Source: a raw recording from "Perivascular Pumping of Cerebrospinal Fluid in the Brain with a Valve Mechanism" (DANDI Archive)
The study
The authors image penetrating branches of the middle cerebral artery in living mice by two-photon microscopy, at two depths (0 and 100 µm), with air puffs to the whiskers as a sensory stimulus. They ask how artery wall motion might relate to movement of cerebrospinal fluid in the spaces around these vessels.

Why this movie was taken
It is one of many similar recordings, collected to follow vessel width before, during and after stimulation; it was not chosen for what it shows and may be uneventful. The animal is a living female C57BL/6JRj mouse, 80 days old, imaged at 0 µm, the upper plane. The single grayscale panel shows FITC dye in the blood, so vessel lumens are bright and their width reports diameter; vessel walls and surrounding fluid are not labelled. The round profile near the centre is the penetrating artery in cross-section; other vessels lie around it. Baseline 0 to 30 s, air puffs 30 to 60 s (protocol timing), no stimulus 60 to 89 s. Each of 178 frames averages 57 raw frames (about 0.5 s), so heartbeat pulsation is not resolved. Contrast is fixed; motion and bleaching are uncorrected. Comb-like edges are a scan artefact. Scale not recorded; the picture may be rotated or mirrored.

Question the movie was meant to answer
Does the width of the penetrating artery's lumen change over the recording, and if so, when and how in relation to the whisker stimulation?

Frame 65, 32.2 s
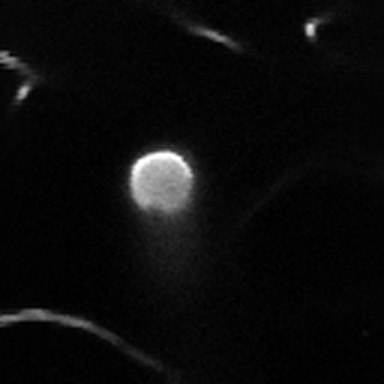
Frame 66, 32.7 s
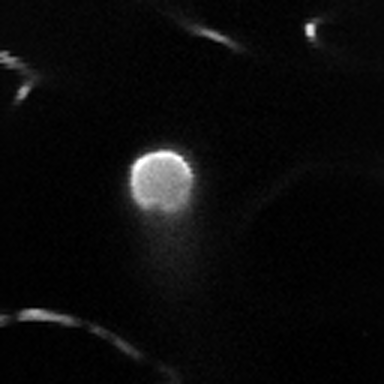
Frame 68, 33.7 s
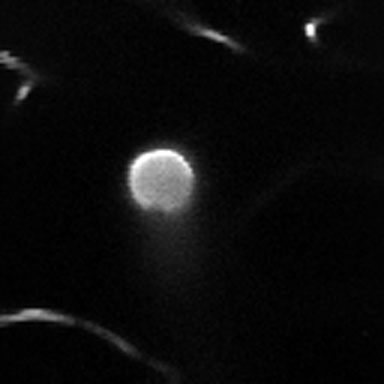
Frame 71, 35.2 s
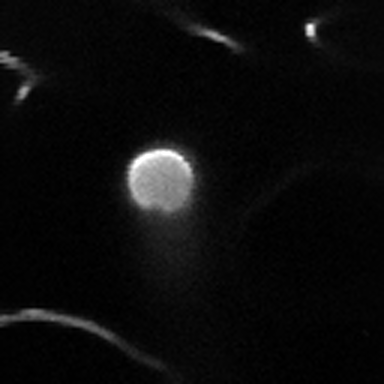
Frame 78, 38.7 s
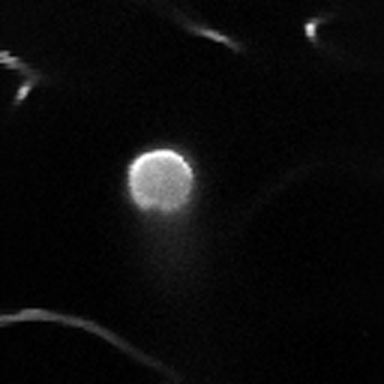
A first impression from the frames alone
A microvessel nearly stalls about 2 s before the artery dilates, and resumes only after the lumen has widened. Seen: the even dye band breaks into dark gaps and bright plasma stretches from 31.2 s, with gaps in almost the same places from 32.7 to 33.7 s. The artery widens from 33.2 to 33.7 s, and the band becomes continuous again by 34.7 s. Known: blood cells exclude plasma dye, and brief stalls occur in cortical capillaries. Inference: flow nearly stopped about 1 s after the puffs were due and before the arterial change, so low arterial width did not cause it. A passing white cell, a pericyte or sphincter contraction upstream, or a movement-related pressure change could do this. Resumption after dilation could reflect higher driving pressure clearing a plug, but the order could be coincidence.

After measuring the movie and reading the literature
Blood cells arrive in a clear capillary, then pause
In a living mouse brain, a tiny vessel that looked almost free of blood cells received some just after the whisker puffs were due; they crept in, nearly stopped for about 1.5 seconds and then seem to have streamed through, but the same vessel also did this without stimulation.

The decisive test, cell speed in raw 113 Hz frames, could not be run, so causes stay open.

Seen. A thin vessel below the artery is evenly bright until 30.7 s; by 31.2 s dark gaps cut it. The gaps step along, then nearly stop in frames 66-69 with a small backward step. The artery starts widening at about 33 s. The first reader's frames, order and near-stop are therefore right. Vessel position, width and artery brightness hardly change. Half-second averaging blurs fast cells into an even band but cannot create gaps fixed over several frames; it can hide fast movement, so early speeds are uncertain.

Changed. A stall presumes ordinary cell flow beforehand. Plasma away from the gaps is only 1.01 times baseline brightness in 9 frames here and 1.04 in 14 frames of recording 5 (1.04 and 1.05 after artery correction). Averaging preserves mean occupancy, so the resting vessel probably held 1-5% cells, at most about 12%. Its fluctuations do not exceed those of artery or haze, whereas they are seven to nine times larger when it is dim. The band that returns at 34.7 s is still dim (0.53-0.58 in frames 73-79) and recovers only by 40.7 s. The best reading is cells arriving, pausing, then streaming. Against it, the mid-vessel later brightens by 11-17% locally, and seven baseline frames dip slightly.

Repeats. Slow or parked gaps occur in 2 of 5 other movies. In recording 5 of this capillary they occur from frame 13 without stimulus and again in 77-135, with reversals. In mouse 310 a different capillary holds parked gaps for about 9 and 18 s, but is seldom clear, so the cell-free resting state is shown for one capillary only. Gaps change near puff onset, before dilation, in 2 of 3 recordings, which may be chance: both vessels change at other times too. Resuming only after dilation holds in 1 of 3: in mouse 310 gaps move before dilation and park during it. Shift tests find no relation to artery width, with low power.

Untested. Near-balanced pressures with uneven cell sharing, a white-cell plug, or an upstream sphincter could each act; none is visible.

Known. Brief, recurrent capillary stalls are in print (PMC10495839; PMC12340613). What is left is a detailed case of arrival, pausing and reversal in one capillary. The source paper was not found.

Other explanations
(A) Stall of ordinary cell flow, cleared by higher pressure after dilation: about 20%. For: near-stop is real and ends as the artery widens; recording 5's baseline event ends at frame 37 beside a dilation at 36. Against: plasma-like baseline; recording 5's second event ends at 135, before dilation at 142; in mouse 310 gaps leave their 9 s rest about frames 60-63, before dilation from 66, and gaps park again at 67-70 during the dilation. Shift tests of vessel state against diameter and its slope: p 0.20-0.51 in two recordings, low power.
(B) Upstream white-cell plug, sphincter or pericyte: possible upstream cause, about 35%; inlet unseen, nothing labelled.
(C) Uneven cell sharing at branches with near-balanced end pressures: about 40% as upstream cause; reversals in both movies of this capillary favour it; untested.
(D) Triggered by puffs (or startle movement): about 25%. For: 2 of 3 recordings with resolved gaps change within about 1 s of nominal onset, both before dilation (mouse 312 recording 1; mouse 310). Against: recording 5 has a bout from frame 13 without stimulus and none at onset (next at 77); mouse 310 changes often anyway; puff timing is protocol only.
(E) Depth excursion, scanning or averaging artefact: <3% for the gaps.

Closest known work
Nearest opened: PMC10495839 (passages), spontaneous capillary stalls by Bessel two-photon, most <8 s. Same: brief interruptions in single capillaries. Left here: cells arriving after a clear period, and reversals, which the passages read do not describe. PMC12340613 (passages): stalls lower oxygen and recur in the same capillaries; differs, point measurements. PMC6750893 (passages): uneven red-cell distribution makes capillary flow fluctuate; same candidate mechanism, mostly simulation. PMC6971292 (passages): precapillary sphincters dilate with whisker stimulation and cell flux rises 25%; stalls on constriction in spreading depolarisation; no pre-dilation stall in passages read. PMC9204343 (passages): neural activity helps clear microsphere plugs, and cites Erdener 2019 for fewer stalls with whisker stimulation; differs, artificial plugs. Not available: PMC6501506 (Erdener 2019) and PMC28114 (Kleinfeld 1998), the likeliest earlier descriptions; lead only.

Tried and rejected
Depth, drift, duplicate-frame and saturation artefacts rejected for the gaps. Link to artery diameter not found. Shifts of +/-20 px/frame in a check reach the search limit and may be aliased; only small shifts with high correlation are used for the near-stop and reversals. Lines in other fields were hand-placed. Vessel-wide brightness changes shared between vessels in mouse 314, and its toggling dark spot, were left uninterpreted. An earlier three-segment plasma ratio was replaced by the 23-frame one.

